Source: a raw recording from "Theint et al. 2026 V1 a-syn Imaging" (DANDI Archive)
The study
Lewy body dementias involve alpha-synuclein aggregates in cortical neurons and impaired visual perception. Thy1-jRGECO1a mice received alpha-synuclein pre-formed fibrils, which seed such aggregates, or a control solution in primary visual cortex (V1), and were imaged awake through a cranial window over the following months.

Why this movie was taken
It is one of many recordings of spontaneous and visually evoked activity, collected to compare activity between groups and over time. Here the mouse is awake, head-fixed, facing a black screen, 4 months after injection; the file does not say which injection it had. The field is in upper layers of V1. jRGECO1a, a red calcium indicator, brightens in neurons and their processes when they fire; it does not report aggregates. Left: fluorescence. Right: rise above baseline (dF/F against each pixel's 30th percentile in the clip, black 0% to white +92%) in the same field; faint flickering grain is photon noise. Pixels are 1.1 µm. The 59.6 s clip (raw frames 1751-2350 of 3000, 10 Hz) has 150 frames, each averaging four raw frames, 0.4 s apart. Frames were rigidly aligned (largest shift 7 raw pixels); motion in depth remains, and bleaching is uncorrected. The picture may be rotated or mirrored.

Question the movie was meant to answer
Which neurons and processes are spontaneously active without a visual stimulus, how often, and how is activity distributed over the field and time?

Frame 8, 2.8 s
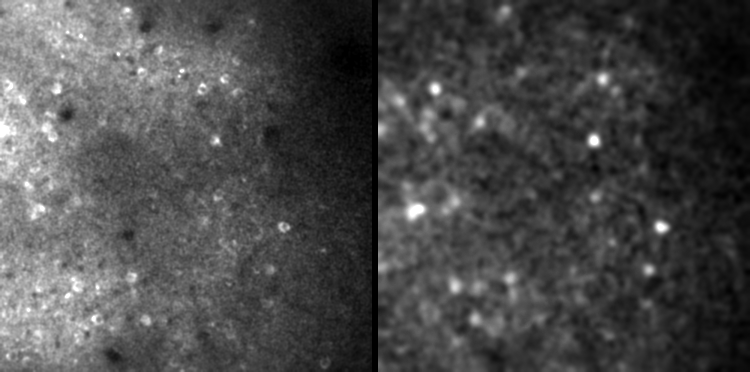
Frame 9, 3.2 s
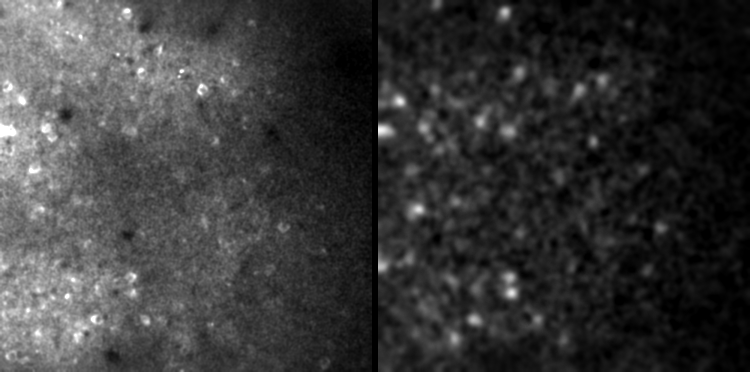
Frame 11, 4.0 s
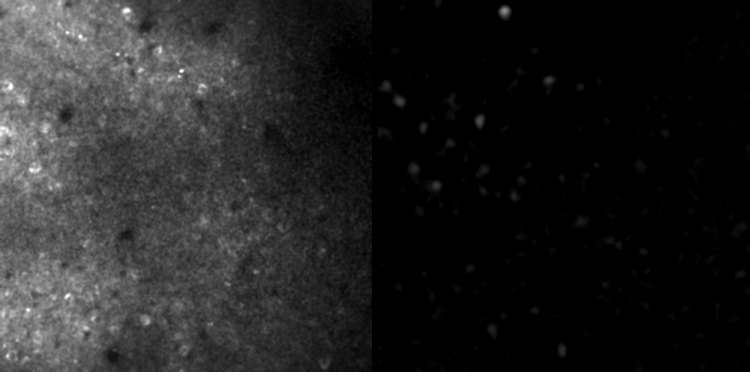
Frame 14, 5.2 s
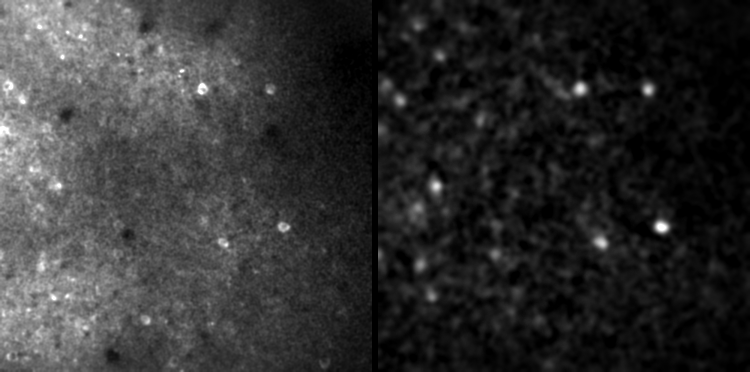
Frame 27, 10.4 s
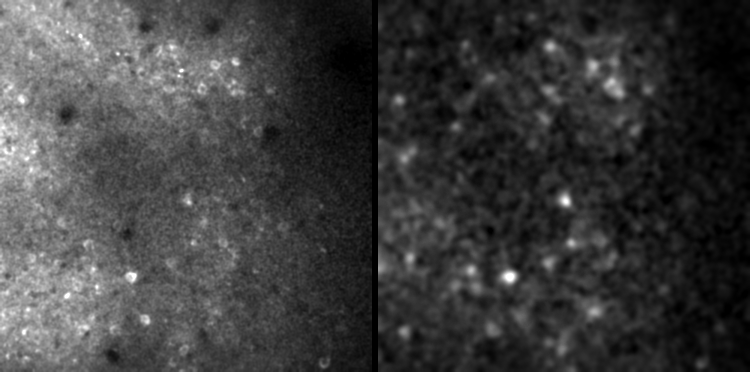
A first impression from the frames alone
The same dispersed set of about four neurons seems to fire in two shared events 45 s apart. Seen: four of the strong somata at 2.8 s appear in the same places among the strong or moderately raised somata at 48.4 s, and the central one stays strong at 49.2 s. Earlier notes matched only two. Neuropil at 48.4 s is about 19% above baseline, against 33% at 2.8 s. The 36.0 s event (27%) clearly contains only the dimmer-side member, and the 10.4 s event clearly contains none, so a larger overall drive does not explain the match. Known: spontaneous activity in mouse V1 can reactivate ensembles. Inference: this is a specific distributed assembly that returns, possibly with shared input. Two events cannot exclude chance among cells that are simply excitable.

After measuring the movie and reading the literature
Same scattered neurons fire together twice, 45 s apart
In one 60-second clip from one awake mouse facing a black screen, the same four scattered visual-cortex neurons, within a larger group, fired together in two brief bursts about 45 seconds apart, more than their overall activity predicts; the cause was not recorded.

What was not testable comes first. No behaviour record, unaveraged recording, evoked session or same field on another day was available, so the cause and the longer recurrence of this pattern are untested.

What is seen: four of four named neurons brighten in both of two events, at 2.8 s and 48.4 s, in the same pixels. Of the 15 busiest 1.2-s windows, only three contain all four, and two of those are one burst; the other 12 contain at most two. The four belong to a larger overlap: windows 7-9 and 124-126 share 20 of 250 detected sources, where swaps keeping each source's rate and each window's population count expect 8. It is the top of 62 distant pairs, unmatched in 600 shuffles, and survives thinning and removal of the four.

Several measurements weaken this. Single-frame overlap (7 vs 2.9) is only nominally unusual, 0.8-s bins rank the pair 51st of 1,830, and stricter thresholds lose corrected significance. Keeping each source's activity within the two active epochs explains the full-event overlap (23 vs 21.2, p 0.32); a nominal 1.2-s excess remains (20 vs 13.5, p 0.012). The four are not reliably correlated within those epochs outside the bursts (0.155, p 0.12), and firing order does not repeat.

For selectivity, a comparably busy event at frames 26-28 shares fewer sources with the second burst than expected (5 vs 13.7), and the 20 shared sources correlate weakly but consistently outside both events (0.126 vs 0.001).

I infer that a shared state returned and recruited its preferred cells. A dedicated assembly is possible but not shown.

Could the processing have made it? The 0.4-s averaging can merge successive firing into apparent synchrony, so 'together' means within 0.4-1.2 s; it cannot link events 45 s apart. The clip is 600 of 3,000 raw frames, so its two events may be untypical. The display baseline does not create it, because traces came from the fluorescence panel. Depth motion is a live though small alternative: quiet structure at the two times matches slightly better than at other times, yet members brighten without one another.

Elsewhere, one of five movies had a comparable pair and neither other clip of this mouse did; the test misses planted groups of four, so these negatives are weak.

The paper could not be opened. Nearest known is PMC8376248: spontaneous ensembles in awake mouse visual cortex that recur beyond shuffles. Only this instance is left as new.

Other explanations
1. A specific recurrent assembly independent of behavioural state (about 20%). AGAINST: within active epochs but outside the bursts the four are not reliably correlated (0.155, p 0.12); members fire without the others (ring at 14, 91, 135; central at 131); firing order does not repeat (Spearman 0.30, p 0.16, 23 sources); full-event overlap is explained by epoch activity. FOR: selectivity against frames 27 and 91; the four correlate outside both bursts (0.32 vs -0.01 +/- 0.065, p 0.001).

2. Chance among excitable cells, plus selection of this pair (about 12%). FOR: single-frame and 0.8-s results fail correction; 1.2-s results fail it at z>5 and z>6; one clip. AGAINST: corrected significance at z>4 in all three bin phases, after thinning and without the four.

3. Motion in depth bringing the same cells into focus (about 8%). FOR: structure in loosely quiet pixels at 7-9 matches 124-126 best of all distant windows (r 0.08 vs -0.03 +/- 0.036); stricter masking leaves 0.036 vs -0.029 +/- 0.029, still the maximum; dark landmarks 0.046 vs -0.033 +/- 0.039. Quiet-structure correlation was also at the 94th-99th percentile in an earlier version. AGAINST: effects are small and could be residual activity; vessel contrast is steady between epochs; ring and central brighten without each other. No z-shift control could be run, so this is not excluded.

4. Neighbouring different cells, lateral drift or repeated frames: not supported.

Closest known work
PMC8376248 (opened, passages), Long-term stability of cortical ensembles: nearest. SAME: awake head-fixed mice, layer 2/3 visual cortex, two-photon spontaneous activity; co-active groups are found beyond shuffles and some persist for weeks; locomotion was recorded. DIFFERENT: GCaMP6, blue screen, 5-min sessions; here jRGECO1a, black screen, 60 s, one repeat, injection unknown. Left as new: only this instance, not a principle.

PMC5030095 (opened, passages): in darkness 28% of excitatory V1 neurons responded to locomotion and 10% were inhibited. It makes a selective state response plausible; the passages read do not test repeated membership.

PMC5946730 (opened, passages): in darkness locomotion had little overall effect on pyramidal baseline activity, which argues against a uniform running drive.

PMC8643497 (NOT opened; title and opening seen): cortical dysfunction in alpha-synuclein-seeded mice; no claim made about ensembles.

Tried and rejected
Came out against or null: 0.8-s overlap (rank 51 of 1,830); single-frame overlap after correction; stricter thresholds after correction; full-event overlap under the epoch-preserving null; within-epoch correlation of the four; repeated firing order; four of five other movies.
Rejected: population drive alone, by frames 26-28; lateral drift.
Sensitivity: the first planted control used the already strongest pair, so I repeated it in a pair with z near 0. In this movie 4, 8 and 12 planted members gave z 1.7, 2.5 and 3.2: the test sees groups of about a dozen, not four.
Not runnable: all 3,000 raw frames, evoked sessions, behaviour, z-shift control. A check returned nothing; rerun as a check.

